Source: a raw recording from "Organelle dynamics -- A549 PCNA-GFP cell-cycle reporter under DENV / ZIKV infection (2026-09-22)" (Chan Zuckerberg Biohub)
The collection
Live A549 human lung adenocarcinoma cells, endogenously tagged with PCNA-GFP, were left uninfected (well C2) or given Dengue (C3) or Zika virus (C4) at MOI 5, with 28 fields per condition, to follow the cell cycle during infection. 70,000 cells were seeded per well; imaging used the mantis label-free and light-sheet microscope.
This movie: one field of Zika well C4, not selected for what it shows. Left: PCNA-GFP (white), a cell-cycle reporter that marks DNA replication foci in S phase. Right: label-free phase of the same field, one plane. 91 frames, 30 min apart, 3 to 48 h after infection; virus was added before filming. 0.227 µm per pixel. No channel shows which cells are infected. Fluorescence is a projection that may not span the cells' full depth, reduced in size and shown at gamma 0.55 with fixed contrast; bright parts can saturate. Bleaching, drift and focus are uncorrected. Fields of one well can overlap, so they are not independent replicates.

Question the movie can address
How do PCNA signal level, pattern and location, and cell shape, division and survival, behave over time in a culture exposed to Zika virus, to be compared with the uninfected and Dengue wells?

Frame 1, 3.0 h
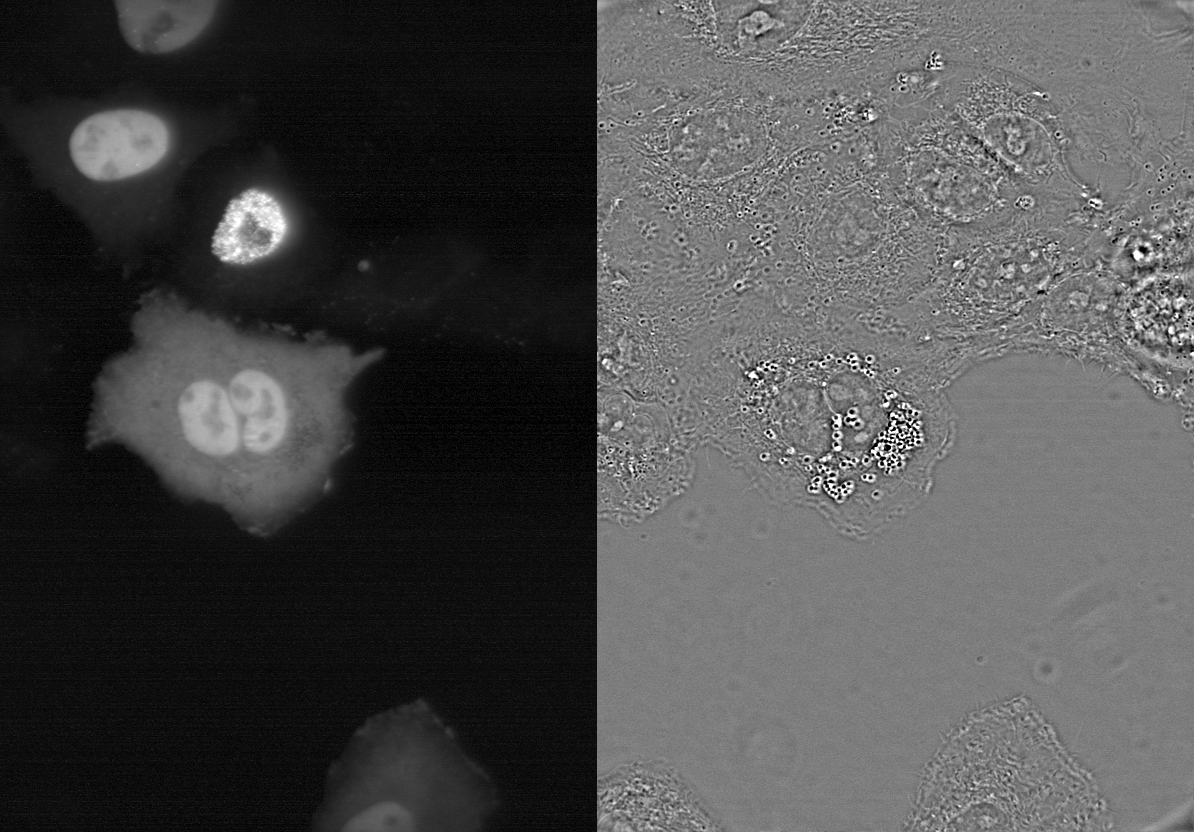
These are A549 lung epithelial cells in a loose sheet bordering bare substrate, with room to spread and divide. PCNA is the sliding clamp that tethers DNA polymerases to the template. It is diffuse in the nucleus in G1 and G2, and gathers into foci where DNA is being copied in S phase, so the tagged protein reports each cell's position in the cycle. Zika, an RNA virus, replicates on ER membranes in the cytoplasm; the experiment asks whether exposure alters cycling, division or survival. At 3 h, infected cells are probably still at entry or early translation, and nothing here shows which cells those are.

One cell is replicating its DNA: PCNA fills its nucleus with many fine foci and spares a nucleolus-like region, which suggests early to mid S phase. Its upper-left neighbour holds smooth nuclear PCNA around dark nucleoli, so it is in G1 or G2, which a single frame cannot separate. Below them, a large cell carries two closely apposed nuclei in the same non-S state and unusually high cytoplasmic PCNA. It probably arose from failed cytokinesis or fusion, likely before any viral effect. Refractile granules around its nuclei may be lipid droplets or vesicles. Phase shows many more cells than the GFP does, so PCNA reports on only a subset.

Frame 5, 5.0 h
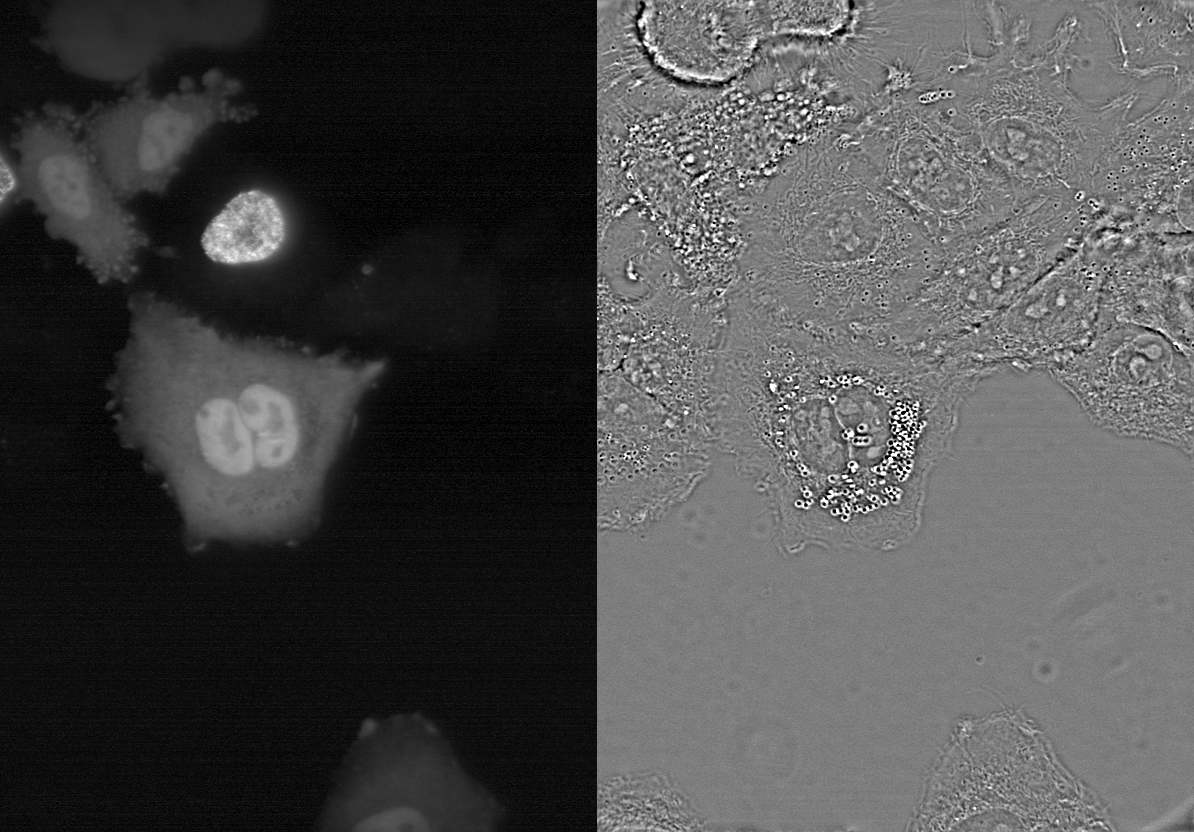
Cells in this exposed culture are still completing mitosis. The smooth-nucleus cell next to the S-phase cell was in G2, which settles the earlier ambiguity: by 4.0 h it has rounded up and PCNA fills the whole cell except a dark bar, the metaphase chromosomes seen edge-on. Nuclear envelope breakdown released the clamp, which is not loaded on condensed chromatin. By 4.5 h two blebbing daughters are respreading, and by 5.0 h PCNA is concentrating in their nuclei again, as expected once rebuilt envelopes resume import.

The cell above it follows: its nucleus is intact at 4.5 h, but at 5.0 h PCNA is dispersed and phase shows a rounded, two-lobed body held by retraction fibres, probably in cytokinesis.

The S-phase cell keeps replicating, its foci now spread more evenly and its dark central region less distinct. The binucleate cell stays out of S phase and ruffles toward open substrate. Neither division reveals whether these cells are infected.

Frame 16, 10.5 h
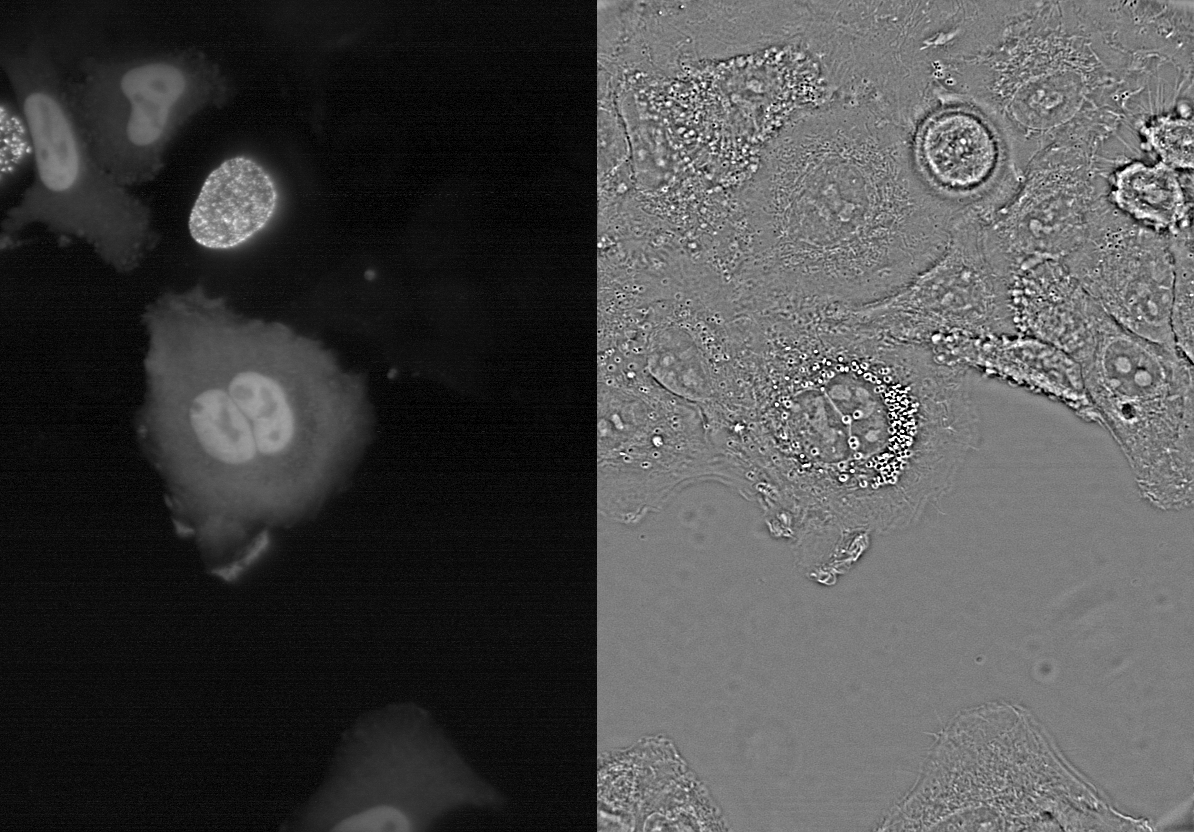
The replicating cell is moving along its normal replication programme. Its fine, crowded PCNA foci give way by about 8 h to more discrete dots, with a row along the nuclear rim that persists to 10.5 h. This suggests mid S phase, as copying shifts from open chromatin toward the later-replicating chromatin at the nuclear periphery. A neighbour at the field edge has coarser, better separated foci and is probably further along.

The two daughters seen at 5 h have entered G1: PCNA has left the cytoplasm for smooth, enlarging nuclei, one elongated and one bent, as import continues and the cells flatten.

Division is frequent among the PCNA-dim cells. Near the sheet margin one cell rounds at 7.0 h and is two daughters by 7.5 h; the cell beside it rounds at 8.0 h, is two blebbing daughters at 8.5 h, and is respreading by 10.5 h. At 10.5 h another blebbing pair has formed at the field edge and a mid-sheet cell has just rounded, probably into mitosis.

The binucleate cell remains outside S phase, ruffling while its granules gather closer around its nuclei. No death or arrest attributable to Zika is evident yet.

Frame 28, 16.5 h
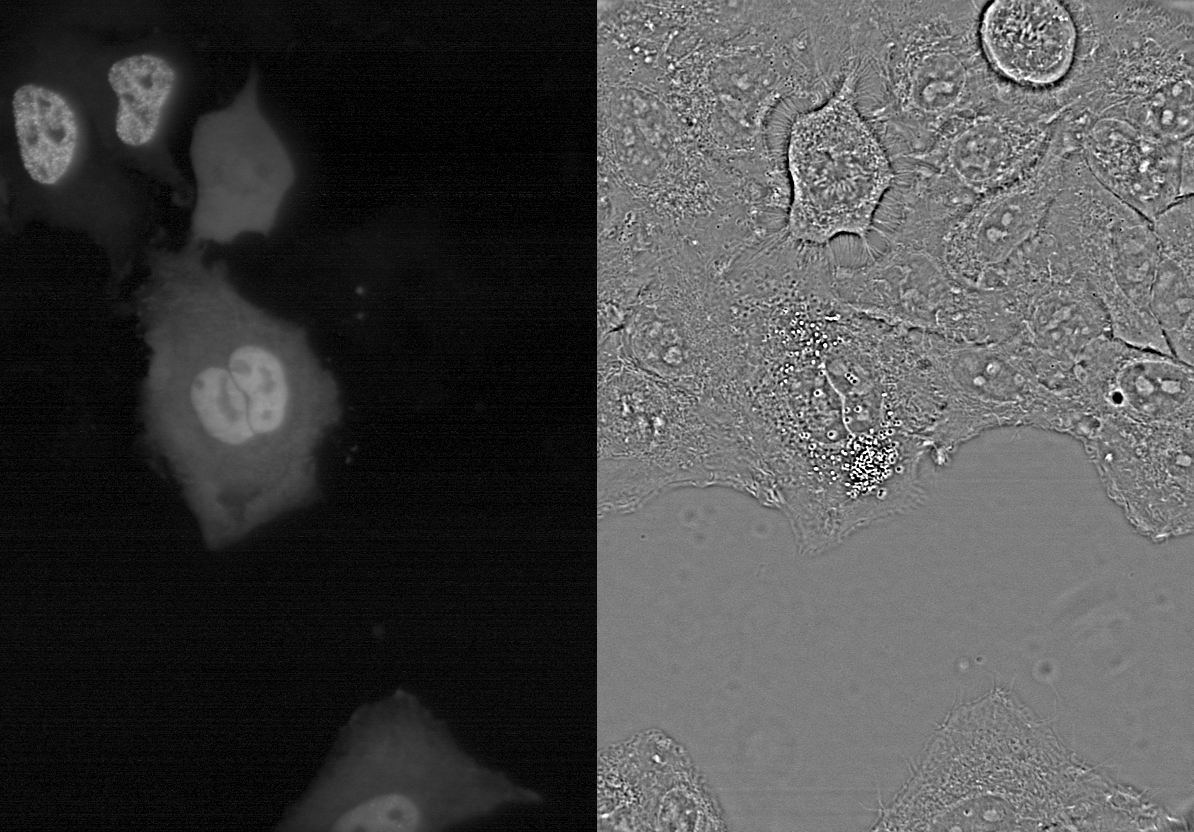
The long-tracked replicating cell finishes S phase and enters mitosis. Its PCNA foci become fewer, larger and brighter by 14.5 h, the late-S pattern of clustered forks in late-replicating heterochromatin. By 15.5 h PCNA is smooth, as clamps are unloaded when copying ends, though the nucleus is notched, with a PCNA-poor band across it that may be a nucleolus or a fold. By 16.5 h PCNA fills the retracting cell, whose retraction fibres and central rosette-like texture suggest prometaphase. S phase was visible for at least 11.5 h, but G2 lasted under about 2 h, so there is no G2 arrest here.

The two daughters start replicating together: smooth at 12.5 h, both carry foci outside their nucleoli at 13.0 h. G1 therefore took about 8.5 h, probably synchronised by shared inherited regulators. The edge neighbour lost its coarse foci by 12.0 h, supporting its late-S assignment.

Among PCNA-dim cells, the one rounded at 10.5 h is two daughters by 11.5 h, confirming mitosis, and another has rounded by 16.5 h. The binucleate cell still does not replicate. Cycling continues, without revealing who is infected.

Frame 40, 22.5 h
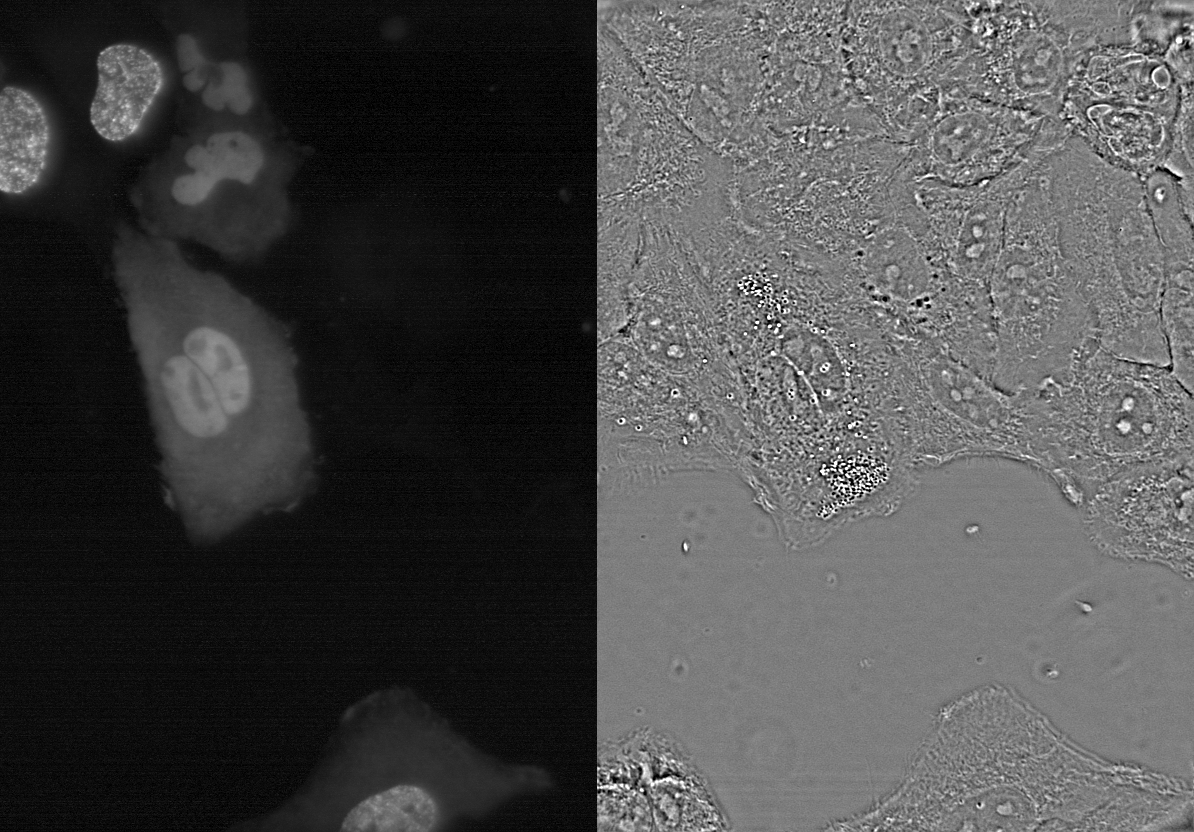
The cell that entered mitosis at 16.5 h divides, but its daughters rebuild abnormal nuclei. Two cells are separate by 17.5 h, with PCNA still dispersed; from 18.0 h PCNA re-enters nuclei that are clearly lobed by 19.0 h and remain so at 22.5 h, whereas the first pair's nuclei were less lobed at a similar age. The mother's nucleus was already notched before division, so inherited shape, uneven chromosome segregation or faulty envelope reassembly could each contribute. In other human cells Zika builds a large replication compartment beside the nucleus (PMC13517270), so pressure from one is possible, but infection is unmarked and lobed daughter nuclei also form in uninfected fields.

The cell across the gap enters S phase: smooth at 16.0 h, faintly dotted at 16.5 h and full of foci around dark nucleoli at 17.0 h. The earlier daughters advance through S phase, their fine PCNA foci becoming brighter, more discrete dots after at least 9 h of replication. The binucleate cell still does not replicate.

Among PCNA-dim cells, one near the gap's far side has stayed compact since about 18 h, longer than an ordinary mitosis. At the sheet's upper edge two adjoining cells contract and by 22.5 h hold large, sharply outlined vacuoles around their nuclei. This may be stress; death is not established.

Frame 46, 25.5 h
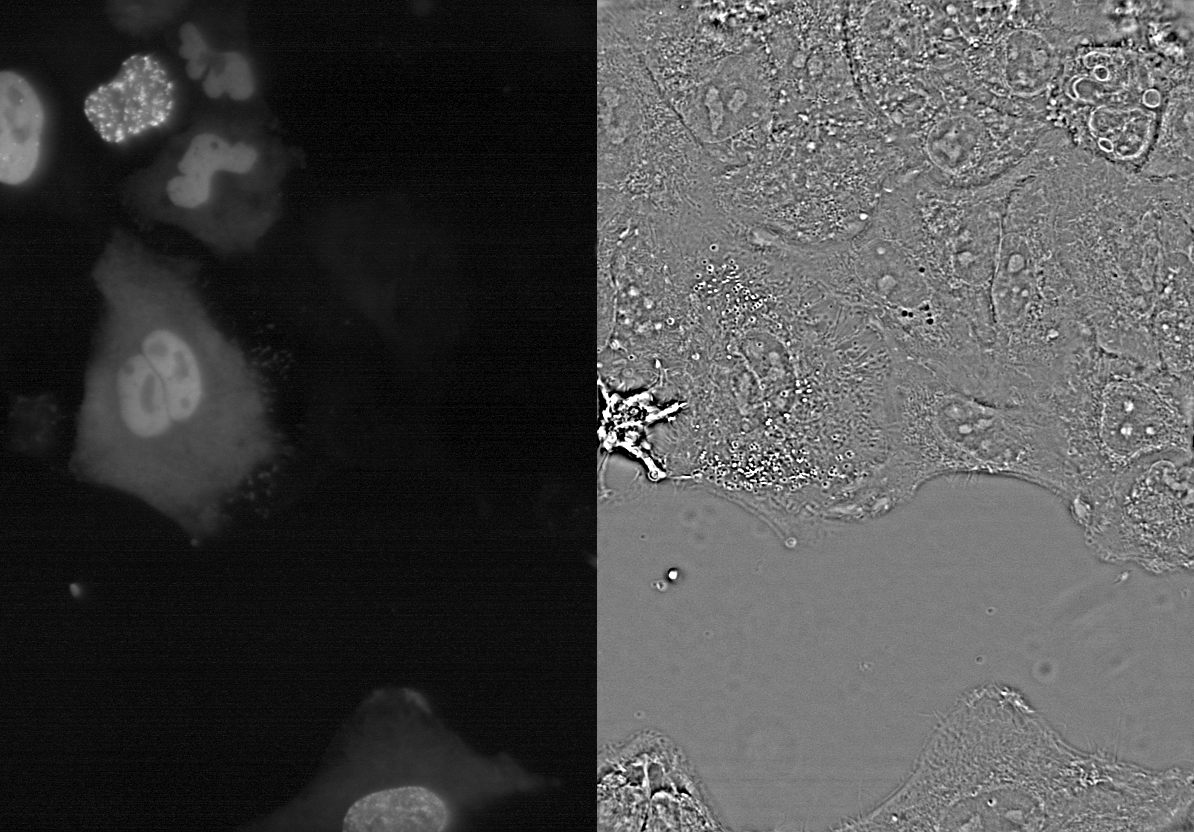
A PCNA-dim cell beside the binucleate cell is probably dying, the first likely death here. By 23.0 h it is a rounded mass of blebs, and by 25.5 h a shrunken, spiky remnant with no daughters, which fits apoptosis better than mitosis. Zika could be the cause, but infection is unmarked and the uninfected well must show the background death rate. The two adjoining cells at the sheet's upper edge persist with large vacuoles; Zika induces paraptosis-like vacuoles in neural progenitors (PMC9555206), but general stress could vacuolate cells too.

Replication continues nearby. In one first-pair daughter, large late-S foci at 25.0 h are nearly gone by 25.5 h as clamps unload, so S phase took about 12.5 h. Its sister still has clustered late-S foci, so their synchrony is loosening. The cell across the gap keeps its fine foci 8.5 h after they appeared.

The lobed daughters remain smooth, probably in G1 about 8 h after division. The non-replicating binucleate cell shifts toward the dying cell, leaving PCNA-containing fragments along its retracting edge, while its granules disperse.

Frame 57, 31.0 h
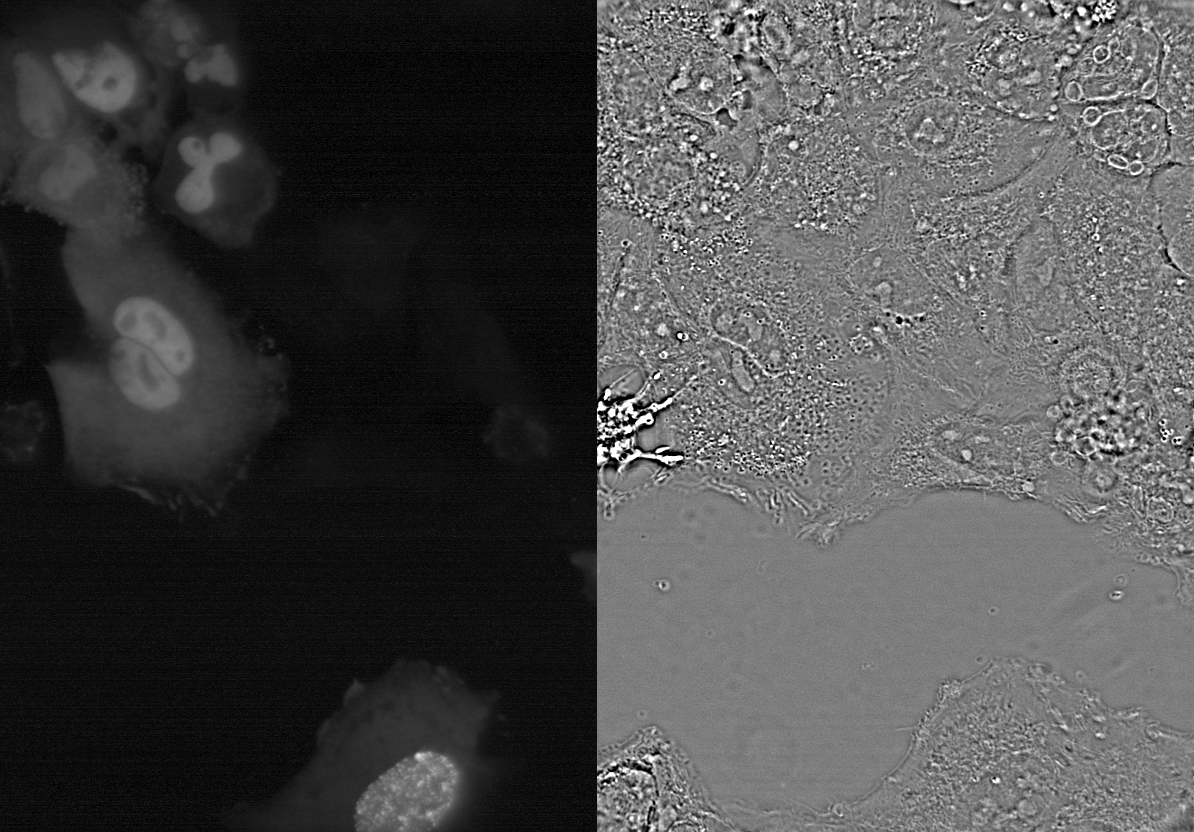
The first-pair daughter that finished S phase earliest completes another cell cycle, so this lineage divides again about 24 h after its last mitosis. Its nucleus is intact at 27.5 h; by 28.0 h PCNA is dispersed through a retracting mitotic cell, and by 29.0 h two daughters are visible. PCNA has only weakly re-entered their nuclei by 31.0 h, and one still blebs, a slower recovery than in earlier divisions here. Delayed envelope repair, impaired import or stress could explain it, but uninfected daughters can also take 2-4 h, so this delay alone is not abnormal. The sister unloads its last foci by 27.5 h and remains in G2 at 31.0 h, already longer than its sibling did.

The lobed daughters still lack foci 13.5 h after division, against about 8.5 h for the first pair, suggesting prolonged G1 or arrest, perhaps after faulty mitosis or through infection. The cell across the gap gains coarser foci, moving toward late S.

More PCNA-dim cells are probably dying. One near the sheet margin blebs from 28.0 h and is a granular mass without clear daughters by 31.0 h; other blebbed masses appear along the upper field edge from 26 and 28 h and do not respread. The two vacuolated cells persist.

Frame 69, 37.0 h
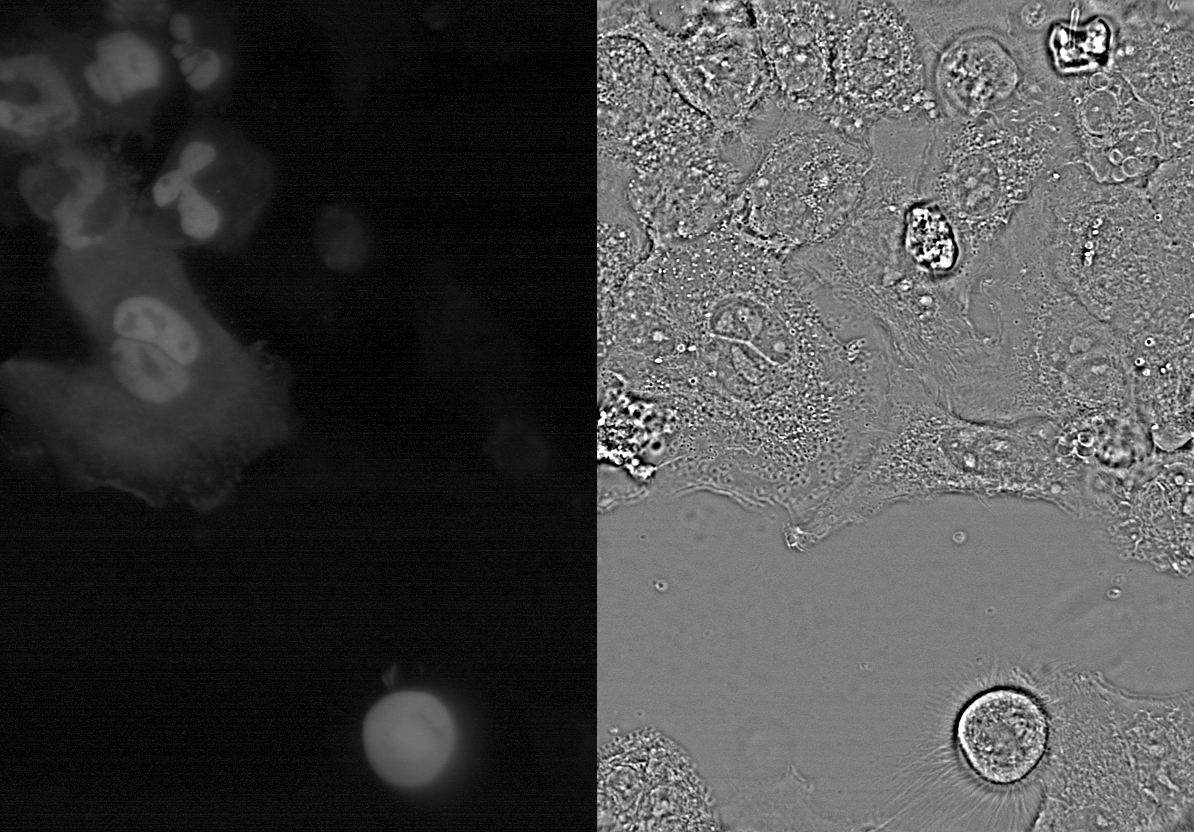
Death among PCNA-dim cells becomes more frequent while a neighbour still completes its cycle. One mid-sheet cell blebs violently at 33.0 h, then condenses into a small dense body without daughters, which fits apoptosis. At the upper edge, two more bleb by 32.5 h: one, probably the upper of the two vacuolated cells, shrinks into a refractile remnant, while the other becomes a smooth, rounded, granular cell of uncertain fate. The lower vacuolated cell stays attached. In other work Zika-infected A549 cells begin to round from about 24 h after infection (PMC9431523), and uninfected fields of this age hold few such bodies, so infection is a likely but unproven cause.

The cell across the gap still has large late-S foci at 33.0 h and unloads its clamps by 34.0 h, so its S phase took about 17 h against 12.5-14.5 h in the first pair; slowed replication or ordinary variation could explain this. PCNA is dispersed at 36.5 h and the cell is round on retraction fibres at 37.0 h, so it has entered mitosis after about 2.5 h of G2.

The first-pair sister remains intact and smooth, about 9.5 h after S phase, suggesting G2 delay. PCNA has re-entered its sibling's daughters, but their nuclei are curved and hollowed. The lobed daughters still lack foci 19.5 h after division, strengthening the case for arrest.

